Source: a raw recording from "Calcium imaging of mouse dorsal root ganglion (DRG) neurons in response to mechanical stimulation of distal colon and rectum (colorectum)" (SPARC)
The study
The authors keep the colorectum, spinal nerves and DRGs connected ex vivo in warm Krebs solution, apply distension, mucosal shear and chemicals to the colorectum, and image whole ganglia to characterize the chemosensitivity of colorectal afferents and map them.

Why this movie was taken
It is one of many routine recordings, not chosen for its content. It shows the L1 DRG of a male mouse, 25.8 weeks, zymosan group (treatment not described). The file name indicates mucosal shear (fluid flow along the lining; 20-30 ml/min in the record); onset times are not recorded. VGLUT2 sensory neurons express GCaMP6f (brighter when calcium rises); only a small share of a ganglion's neurons serve the colon. Widefield. Top: fluorescence, reduced in size. Bottom: same field, aligned, each spot's rise over its baseline relative to its surroundings (black none, white 4%), lightly smoothed; it hides field-wide changes, and movement, focus shifts or debris can light it up. Rings or crescents there are probably dust. 175 frames, listed as 0 to 34.8 s, one kept in 12, so brief events can be missed; the record's frame rate and pixel size don't fit this file. No scale.

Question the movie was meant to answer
Do any neurons in this ganglion change fluorescence during the recording, and if so which, when and how?

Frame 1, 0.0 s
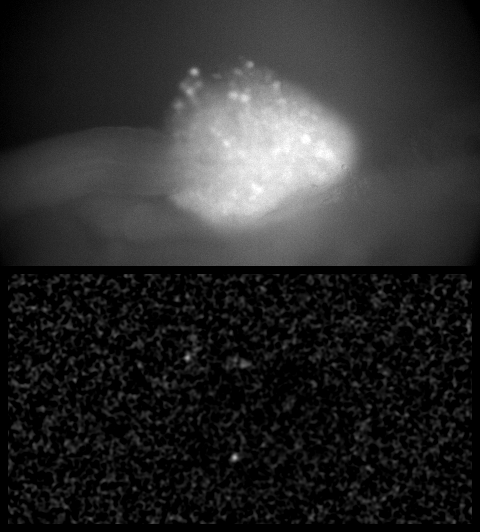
This L1 dorsal root ganglion houses the cell bodies of sensory neurons. Each sends one axon branch to the periphery and another to the spinal cord; the pale band joining one end of the ganglion carries such axons. Colonic afferents are a small minority here, and their endings in the gut wall contain mechanically gated channels. If fluid shear along the mucosa excites them, action potentials should travel up the nerve and can invade the soma, where voltage-gated channels admit calcium and GCaMP6f brightens within a fraction of a second, then fades over a second or so as calcium is cleared. Zymosan is used elsewhere to inflame the colon and sensitize afferents, though its use here is not described.

Most of the ganglion looks quiet. Resting GCaMP6f outlines discrete somata along one margin, while deeper cells blur into a widefield haze. Three places already sit slightly above their baseline: a soma in the marginal cluster, a fainter pair nearby, and a compact spot near the opposite margin. All three lie on or close to visible somata, so these neurons may hold raised calcium, perhaps from ongoing firing. Bleaching of bright cells or a small focus shift could look the same, and one frame cannot link them to shear.

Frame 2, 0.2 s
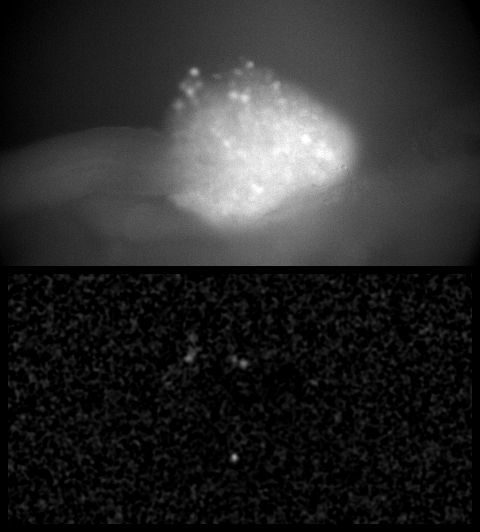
No neuron clearly starts or stops a calcium response in this 0.2 s. The same few cells stay slightly above baseline: a soma in the marginal cluster, the nearby pair, and the compact spot near the opposite margin. Their return in the same places makes random noise an unlikely source. The pair now separates into two points that match two adjacent visible somata, though this may only reflect the weaker background grain in this frame rather than a real rise.

Persistence cannot yet show that they are firing. GCaMP6f takes longer than this interval to fade after a spike, so a transient begun before the recording, continuing discharge, and a bright cell early in bleaching would all look alike here. A decay over the next second or so would favour a transient, while a slow decline shared by many bright somata would favour bleaching or focus drift. The rest of the ganglion shows no localized rise above the grain.

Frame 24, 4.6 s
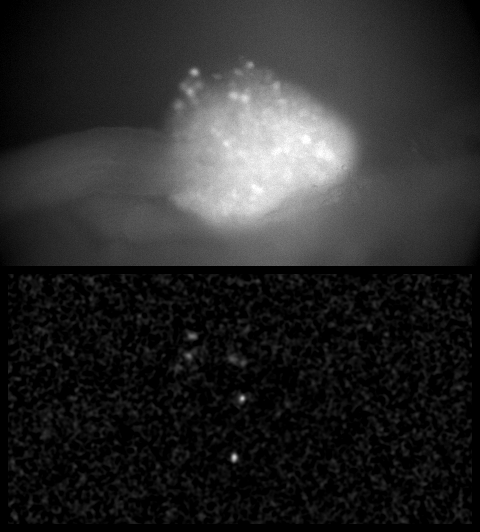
A second neuron, in the middle of the ganglion, now takes up calcium in two waves. Its signal is absent at the start, appears by about 0.6 s, peaks near 1.8 s, sags to about 3.0 s, and climbs to a higher peak at 4.0 to 4.2 s, roughly 6% above its surroundings, before easing at 4.6 s. It is as sharp as the other active somata, so this cell probably lies near the focal plane. The compact spot near the opposite margin also waxes and wanes: it is strong at 1.6 s, weak at 2.4 to 3.2 s, and strong again by 3.8 s. A fall and recovery over a second or two fits renewed spiking, each burst letting in calcium that is then cleared, and argues against bleaching as the explanation for either cell.

The two cells wax and wane within about half a second of each other, which could mean shared input or coincidence. A focus shift is unlikely, since most bright somata do not follow. The marginal cluster and the pair stay only weakly raised without a transient. With no onset time, shear cannot be credited.

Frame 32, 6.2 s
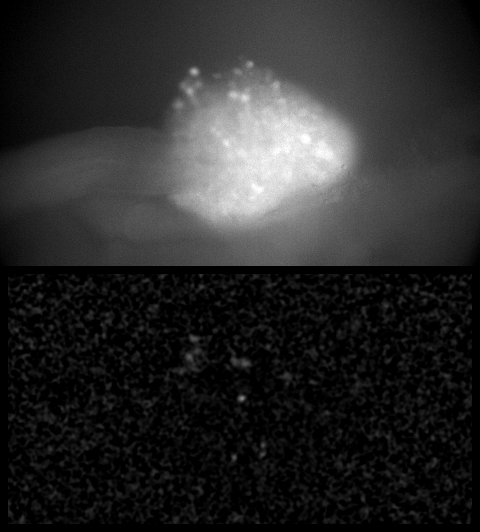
The neuron near the opposite margin is clearing its calcium, while the middle neuron stays high for longer. The first cell fades steadily from about 4.4 s, is clearly weaker by 5.4 s, and is only modestly above the grain at 6.2 s. A smooth fall over one to two seconds is what GCaMP6f shows in DRG somata when spikes stop and calcium is removed (PMC6513768), though the listed timing is uncertain. The middle neuron dips at 4.8 s, regains calcium at 5.2 to 5.4 s and only then declines, so it probably fired again before falling silent.

Their staggered declines make a shared focus change less likely and suggest separate spike trains, even if a common stimulus started both. The marginal cluster and the adjacent pair stay weakly raised without a clear transient. Two faint points, farther toward the tapered end than the fading cell, emerge by about 6.0 s and stand out at 6.2 s. The ganglion does not measurably shift then, so they are probably a weak calcium rise in one or two somata, perhaps from a few spikes.

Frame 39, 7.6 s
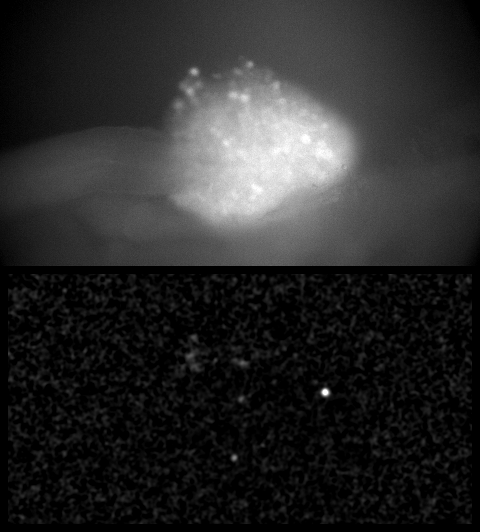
A third neuron, near the upper margin toward the ganglion's tapered end, has just fired strongly enough to load its soma with calcium. It shows nothing clear at 6.8 s, stands out sharply by 7.2 s and is still climbing at 7.6 s, when a small soma is also newly visible there in the fluorescence. This fast, soma-sized rise, with neighbours unchanged, fits spikes opening voltage-gated calcium channels much better than movement or focus drift. The continued climb suggests repeated spikes, though GCaMP6f also takes time to reach its peak.

The neuron near the opposite margin, almost lost in the grain by 6.8 to 7.0 s, rises again by 7.4 s. This repeat supports intermittent bursts. The middle neuron keeps clearing its calcium, so the three are not acting in unison. The two faint points fade by 7.2 s after about a second, which fits a brief, weak response better than movement. The new onset could mark a stimulus reaching this cell's receptive field, but spontaneous firing is equally possible.

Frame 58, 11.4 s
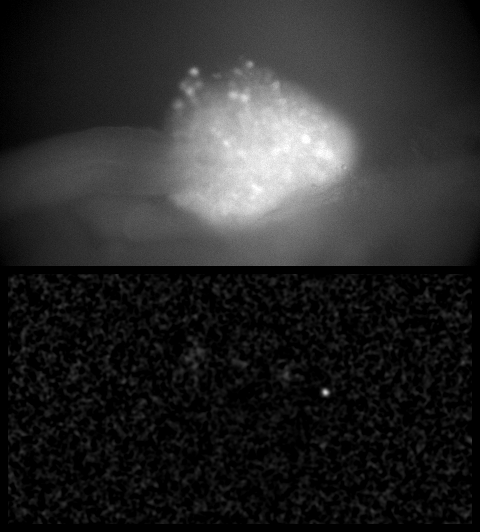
The third neuron is slowly clearing a large calcium load while the other two return to rest. Its fluorescence peaks at 8.0 to 8.8 s, about 11% above its surroundings, and has fallen to roughly half of that by 11.4 s. The 4% ceiling hides most of this early decline, because the rise display stays full until about 10.6 s. Fast rise and slow fall fit a spike burst followed by extrusion, perhaps with mitochondria releasing calcium they took up. Tapering firing could also prolong it, since GCaMP6f alone usually recovers within 1 to 2 s in these somata (PMC6513768).

The neuron near the opposite margin fades by about 8.8 s, so its rebound was brief, and it has not fired detectably again. The middle neuron is also lost in the grain by then. A faint rise near a marginal soma, between the pair and the third neuron, comes and goes from about 9.0 s and is strongest near 11.2 s. It is about twice as broad as the focused somata, so it may be an active neuron out of focus. The marginal cluster and the pair decline slowly together, which suggests baseline drift or bleaching.

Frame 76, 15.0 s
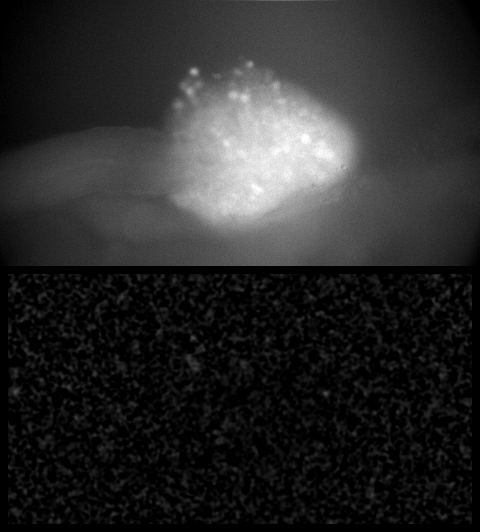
The third neuron has almost finished clearing its calcium. Its soma is still distinct at 12.0 s, drops noticeably by 12.6 s, and is only just above the grain from 13.8 to 15.0 s, with no renewed rise in these frames. The whole transient therefore lasts about 8 s by the listed times. GCaMP6f itself releases calcium faster than that, so if the timing is right, soma calcium stayed raised well after onset. Probably firing continued at a falling rate, or mitochondria slowly returned calcium for the membrane pumps to extrude.

No other neuron starts a convincing response, so activity here remains sparse and unsynchronized. The faint rise between the pair and the third neuron is gone by 12.6 s, so it still does not count as a response. The marginal cluster stays weakly raised and fades slightly by 15.0 s, but its patch is diffuse and changes shape rather than filling one soma. That fits slight tissue movement or drift better than spiking, although weak activity in overlapping cells remains possible.

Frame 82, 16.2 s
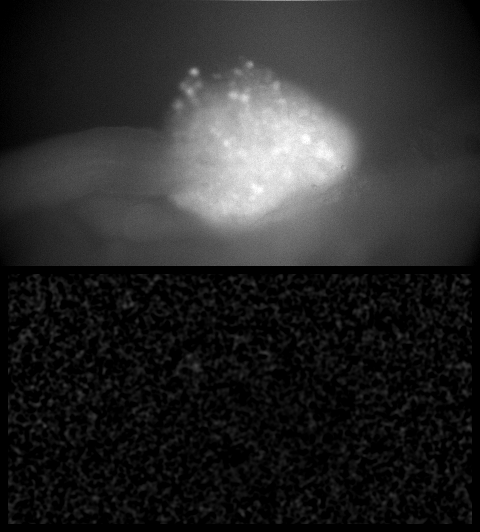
The third neuron has now brought its soma calcium back to about its resting level. Its last faint signal lingers to about 15.6 s and cannot be told from the grain by 16.0 s, so its transient ended roughly 9 s after onset without a second burst in these frames. The neuron near the opposite margin and the middle neuron also stay at baseline, which leaves no clear calcium transient anywhere in the ganglion.

If shear is flowing at this point, it is not driving these cells hard enough to show. In a similar preparation a single spike usually raised GCaMP6f fluorescence by more than 3% (PMC6513768), but the widefield haze dilutes such a rise here and the skipped frames could miss its peak, so isolated spikes cannot be excluded.

The marginal cluster keeps a weak rise that has been sinking since the start, as has that of the pair. With no sharp onset or decay, a decline shared by several bright somata fits slow drift or bleaching better than a burst.

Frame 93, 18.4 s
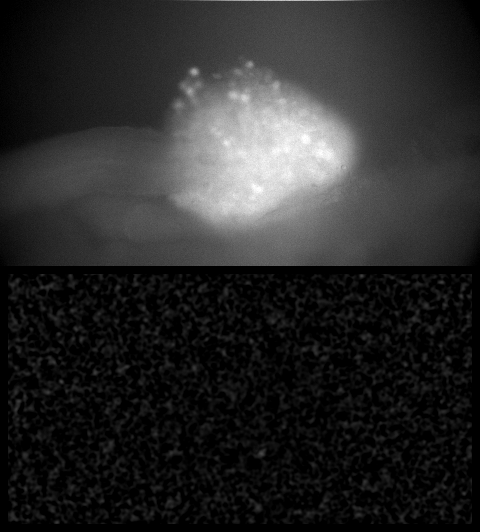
The ganglion stays almost silent, but two other somata give faint signs of calcium entry. A small point on the flank of bright somata at the tapered end is visible from about 17.2 s, peaks at 17.6 s at roughly 2% above its surroundings and fades by 18.4 s. It is soma-sized, and neither the ganglion nor the neighbouring bright somata shift or brighten with it, so it is probably a brief, weak response.

At 18.2 to 18.4 s a second faint rise appears near the opposite margin. It is not at the neuron that was active there early on, but about five soma widths toward the tapered end, where one of the two faint points appeared at 6.2 s. A few spikes in this tipward neighbour could explain it, though it is barely above the grain.

The nerve-side neuron, the middle neuron and the third neuron remain near baseline with no second burst. The marginal cluster's weak rise is nearly lost by 18.4 s, ending a slow decline that suits drift or bleaching better than spiking.

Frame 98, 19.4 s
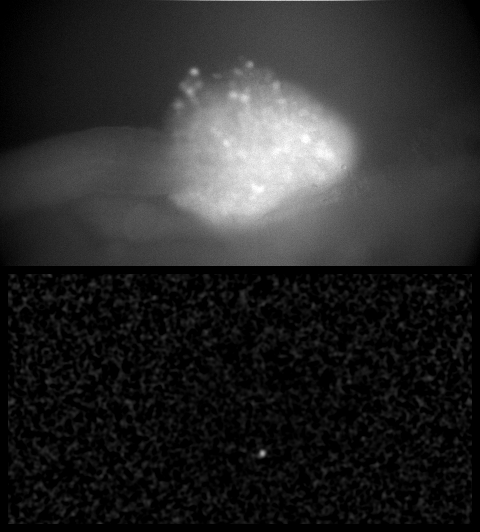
A fourth neuron, the tipward neighbour near the opposite margin, is firing and loading its soma with calcium. Its hint of a rise at 18.4 s lingers at 18.6 s and is nearly lost in the grain by 18.8 to 19.0 s. A compact signal then returns at 19.2 s and is much stronger at 19.4 s, so the earlier flicker was probably a few spikes before a stronger burst. The new rise is confined to one small spot beside or on a bright soma, and nothing else brightens with it. This favours calcium entry during spikes over a focus shift.

The nerve-side neuron that was active at the start stays at baseline. The two sit about five soma widths apart, and the silence of one during the other's burst shows that they are separate cells and that light does not spill appreciably between them.

The middle and third neurons also stay near baseline, so no common drive is apparent. The burst could be ongoing activity or excitation of this cell's endings by shear, and without an onset time these cannot be separated. The marginal cluster's weak rise is no longer visible.

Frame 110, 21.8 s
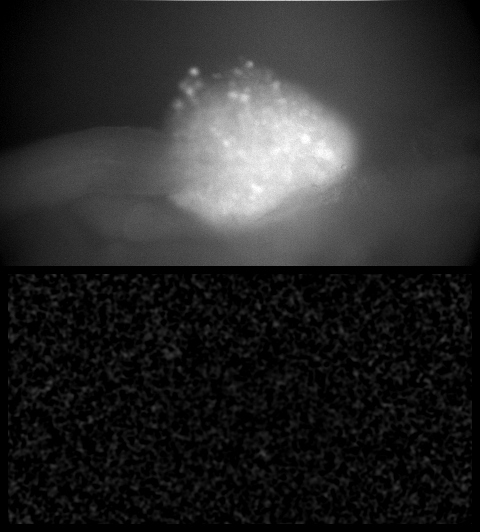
The fourth neuron has ended its burst and is clearing the last of the calcium it took in. Its signal stays strong through about 20.4 s, weakens from 20.6 s, is still clear at 21.4 s and is just above the grain at 21.8 s. The brief plateau suggests that spikes kept admitting calcium for about a second before firing stopped and extrusion took over. In the fluorescence, the bright spot there looks broader at 19.4 s than at 21.8 s, so the active soma may lie against a steadily bright neighbour.

This transient lasts roughly 2.5 to 3 s by the listed times, against about 9 s for the third neuron. Its fall, with a time constant near 1.7 s, resembles the 1 to 2 s recovery of GCaMP6f reported for DRG somata (PMC6513768), so little firing need have continued after the plateau. The nerve-side, middle and third neurons remain at baseline, so this cell again acts alone. A faint patch beside the marginal cluster at 21.8 s is diffuse and seen only once, so it is not yet a response.

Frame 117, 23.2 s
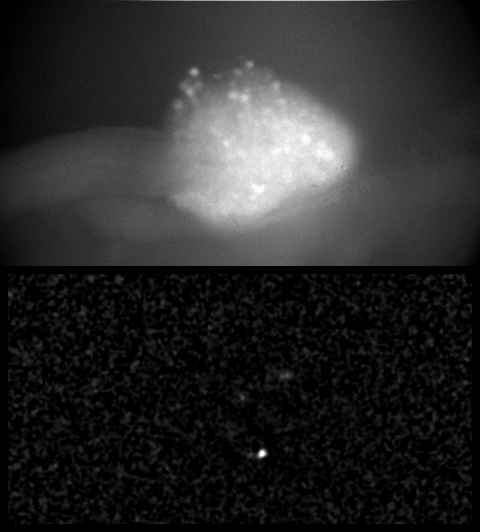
The fourth neuron fires again, and this time two other places in the ganglion appear to take up calcium with it. Little stands out at 22.4 s. This cell's soma begins to rise by 22.6 s, is strong at 22.8 s and sits at the top of the display range by 23.0 to 23.2 s, so spikes are probably still admitting calcium.

A faint point at the middle neuron appears by 22.6 to 22.8 s and is weaker by 23.2 s. A fainter, broad patch between it and the upper margin follows by 23.0 s. It lies where the diffuse rise came and went at about 9 to 12 s, and it is much wider than a focused soma, so it may be one neuron active above or below the focal plane.

Onset within the same 0.4 s hints at a common drive, such as shear reaching several receptive fields, though chance or coupling between neurons is possible. Most other bright somata do not change and the ganglion does not measurably shift, so movement is a poor explanation. The patch beside the marginal cluster is gone by 22.4 s, so it was not a clear response.

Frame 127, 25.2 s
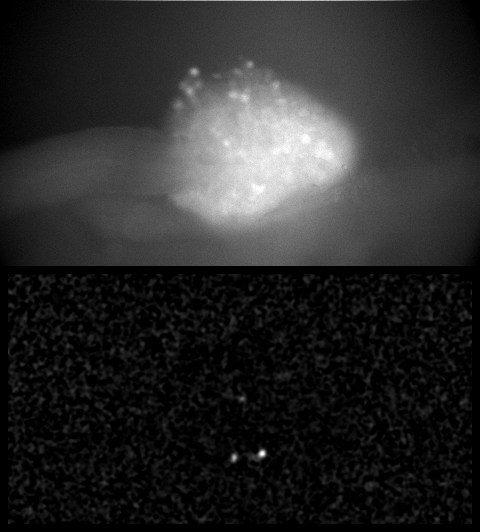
The nerve-side neuron near the opposite margin, the cell active at the very start, joins in again after about 15 s of rest. Its soma is barely above the grain at 24.2 s, distinct by 24.6 s and still climbing at 25.2 s, when a faint spot is visible there in the fluorescence. A compact rise that builds over about a second fits spikes arriving faster than calcium can be cleared.

The fourth neuron, about five soma widths toward the tapered end, stays high throughout. It dips at 24.2 to 24.4 s and recovers by 25.2 s, so its present transient has continued about as long as its first. The middle neuron, lost in the grain from 23.8 to 24.4 s, returns from 24.6 s and peaks weakly near 25.0 s. These rises within about half a second strengthen the case for shared excitation, possibly shear, but chance remains possible.

The broad patch fades slowly and is weak by 25.2 s. It rose and fell over about two seconds without measurable movement of the ganglion, so out-of-focus activity is the likelier reading. The third neuron stays quiet.

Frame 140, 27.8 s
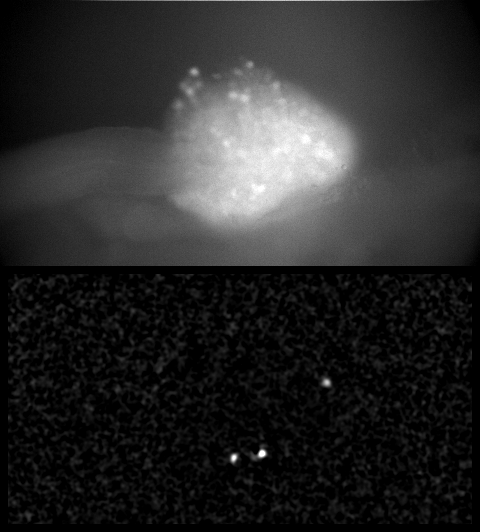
A fifth neuron joins the two active cells near the opposite margin. It lies near the upper margin toward the tapered end, about two soma widths closer to the edge than the third neuron, whose own soma stays at baseline. This soma stayed dark through the third neuron's large burst, so it is a separate neighbour and not a second burst of the same cell. It rises by 26.2 s, stays moderate through 27.6 s, then strengthens sharply at 27.8 s. That stepwise climb suggests some spikes followed by faster discharge.

The fourth neuron has held near the display ceiling for about 5 s apart from its dip near 24.4 s, and the nerve-side neuron keeps gaining calcium and is now a distinct soma in the fluorescence. GCaMP6f would fade within this time after a single burst, so both are probably still firing. Slowly adapting afferents respond this way to a maintained stimulus, but sustained spontaneous discharge would look the same.

The middle neuron fades into the grain by 26.6 s. The overlap favours shared excitation, but onsets spread over seconds imply different thresholds or receptive fields, or independent firing.

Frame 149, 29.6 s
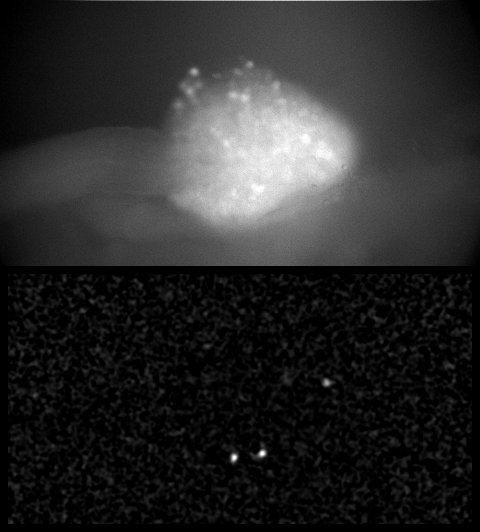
The fifth neuron, near the upper margin, has passed the peak of its burst and is losing calcium, while the two neurons near the opposite margin stay loaded. Its soma peaks at about 28.0 to 28.4 s, some 8% above its surroundings, is weaker by 28.8 s and is clearly dimmer at 29.4 to 29.6 s, though still above the grain. This peak is lower than that of the third neuron beside it, which reached about 11%, and the third neuron itself stays at rest.

The nerve-side neuron shows no lasting decline, so it is probably still firing. The fourth neuron also stays bright, nearly 7 s into its rise, but it is slightly weaker by 29.6 s, perhaps because its discharge is slowing. One cell falling while others hold shows that the overlap does not reflect a shared focus change. A common stimulus could still excite rapidly and slowly adapting endings differently, but independent firing fits equally well.

The middle neuron gives a flicker near 29.2 s that barely clears the grain. A faint, diffuse rise between the pair and the third neuron at 29.6 s is also too weak to call a response by itself.

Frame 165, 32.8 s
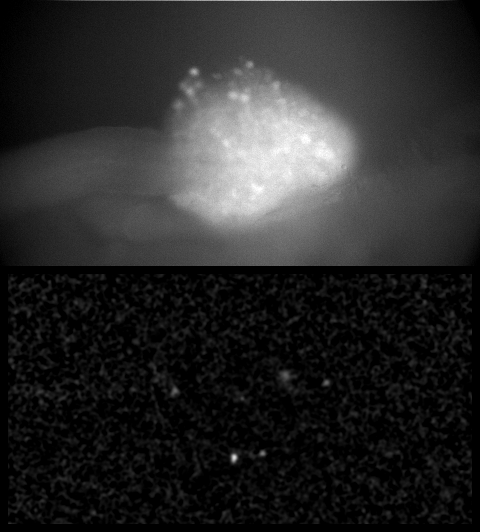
The fourth neuron is losing its calcium, while the nerve-side neuron stays loaded. The fourth dims from 29.6 s and is clearly weaker by 31.2 to 31.4 s, regains some signal at 31.8 to 32.4 s, and is small but still visible at 32.8 s. This slow, interrupted decline suggests that firing tapered off with a late burst. The nerve-side neuron weakens only from about 32.0 s, and continued discharge best explains more than 8 s of raised calcium.

The fifth neuron holds steady from about 29.8 to 31.2 s, drops sharply by 32.2 s and rebounds briefly at 32.6 s. Late spikes probably delayed its recovery. The third neuron beside it shows at most a weak flicker near 31.4 s. The middle neuron returns faintly from about 31.8 s.

The diffuse rise between the pair and the third neuron returns from 30.8 s and strengthens to 32.8 s. Its position repeats and the ganglion stays still, so an out-of-focus active soma is more likely than movement. A patch below the marginal cluster at 32.6 to 32.8 s comes with faint lines along the ganglion's edge. The ganglion as a whole does not measurably shift, so the patch remains unexplained.

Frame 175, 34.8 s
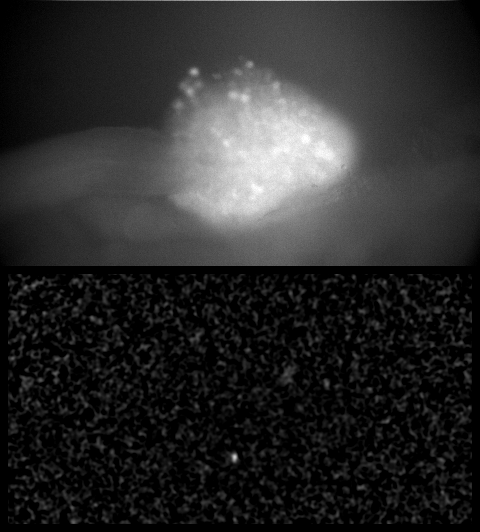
The recording ends with the nerve-side neuron still holding raised calcium while the fourth neuron nears baseline. The fourth neuron's signal is weak at 33.4 s and barely above the grain from 34.0 s, bringing its longest transient toward its end after about 11 s. The nerve-side neuron stays bright some 10 s after onset, but at about 5% above its surroundings it has lost over a third of its signal since 30 to 31 s, so its discharge has probably slowed and not stopped.

The middle neuron peaks weakly at 33.2 to 33.6 s and fades by 34.4 s. The fifth neuron sinks close to the grain by 33.6 to 34.0 s and returns weakly from 34.2 s, at its own place and not at the third neuron's. The diffuse rise persists and is probably a neuron out of focus. The patch below the marginal cluster vanishes by 33.2 s, still unexplained.

Five neurons thus changed during the recording: the nerve-side, middle, third, fourth and fifth cells. A brief weak response at the tapered end and the diffuse rise are probable additions. Their activity is sparse and staggered, and shear remains an unproven cause.

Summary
L1 sensory neurons carry signals from the periphery, and trains of spikes reaching a soma open calcium channels, so GCaMP6f brightens. Most of the ganglion stayed quiet, and five somata fired in staggered episodes. Near the margin opposite the marginal cluster, a nerve-side neuron was active from 0 to about 8.8 s and again from 24.2 s to the end. A fourth neuron, about five soma widths toward the tapered end, probably flickered at 6.2 and 18.4 s, burst at 19.2–22 s, and stayed raised from 22.6 to about 34 s. A middle neuron was active from 0.6 to about 8.6 s and weakly at intervals after 22.6 s. A third neuron, near the upper margin, rose abruptly at about 7 s and recovered by about 16 s. A fifth, two soma widths closer to that margin, rose at 26.2 s, peaked at 28.0 s and was still weakly active at the end.

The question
The movie partly answers it. Yes, neurons change: five convincingly, with peaks of about 6 to 11% above their surroundings, all soma-sized and without matching movement. A point at the tapered end, 17.2–18.2 s, is a probable brief response. The recurring diffuse patch is probably a neuron out of focus, because a recording of the same ganglion labelled as another layer has a sharp, repeatedly bursting soma almost at that place. The marginal cluster and the pair only decline slowly together, which suggests drift or bleaching. The cause is not answered: shear onset is unrecorded and colonic identity is untested. The nerve-side and fourth neurons are also active, irregularly, in a second shear recording and in two probable distension recordings of this ganglion, so this movie alone cannot tie them to shear. One frame in 12 misses brief events, and the listed times may be wrong: a published study with this kind of preparation imaged at 100 frames per second (PMC6513768), which would shorten every interval here by about 40%.

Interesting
1. The nerve-side and middle neurons wax and wane together early, with peaks near 1.7 and 4.2 s and a trough near 3 s. They may share input, but over the whole recording their signals are no more alike than chance alignment would give, and late on the middle neuron rises before the nerve-side one. Confidence is low. Test by correlating full-rate traces across repeated, timed shear and no-flow trials.

2. The nerve-side and fourth neurons overlap for about 10 s late on, although each was active alone earlier. Light spreading between them is unlikely, because each soma stays dark during a burst of the other. Ongoing discharge, or afferents that respond to both shear and distension, a class found in mouse lumbosacral ganglia (PMC6513768), could explain their activity across recordings. Coupling through satellite glia, which increases after colonic inflammation (PMC4602093), is a weaker option at this distance. Confidence is low. Test with no-stimulus recordings, timed stimuli and gap-junction blockers.

3. The fourth neuron gives both a transient of roughly 3 s and one of about 11 s. The short one decays with a time constant near 1.7 s, like the 1 to 2 s GCaMP6f recovery reported for DRG somata (PMC6513768), while the long one falls over about 4 s. Confidence is moderate that firing lasted longer in the second, though slower clearance is possible. Prolonged discharge could be sensitization or a maintained stimulus. Test with simultaneous nerve-fibre recording, timed flow, and comparison with untreated mice.

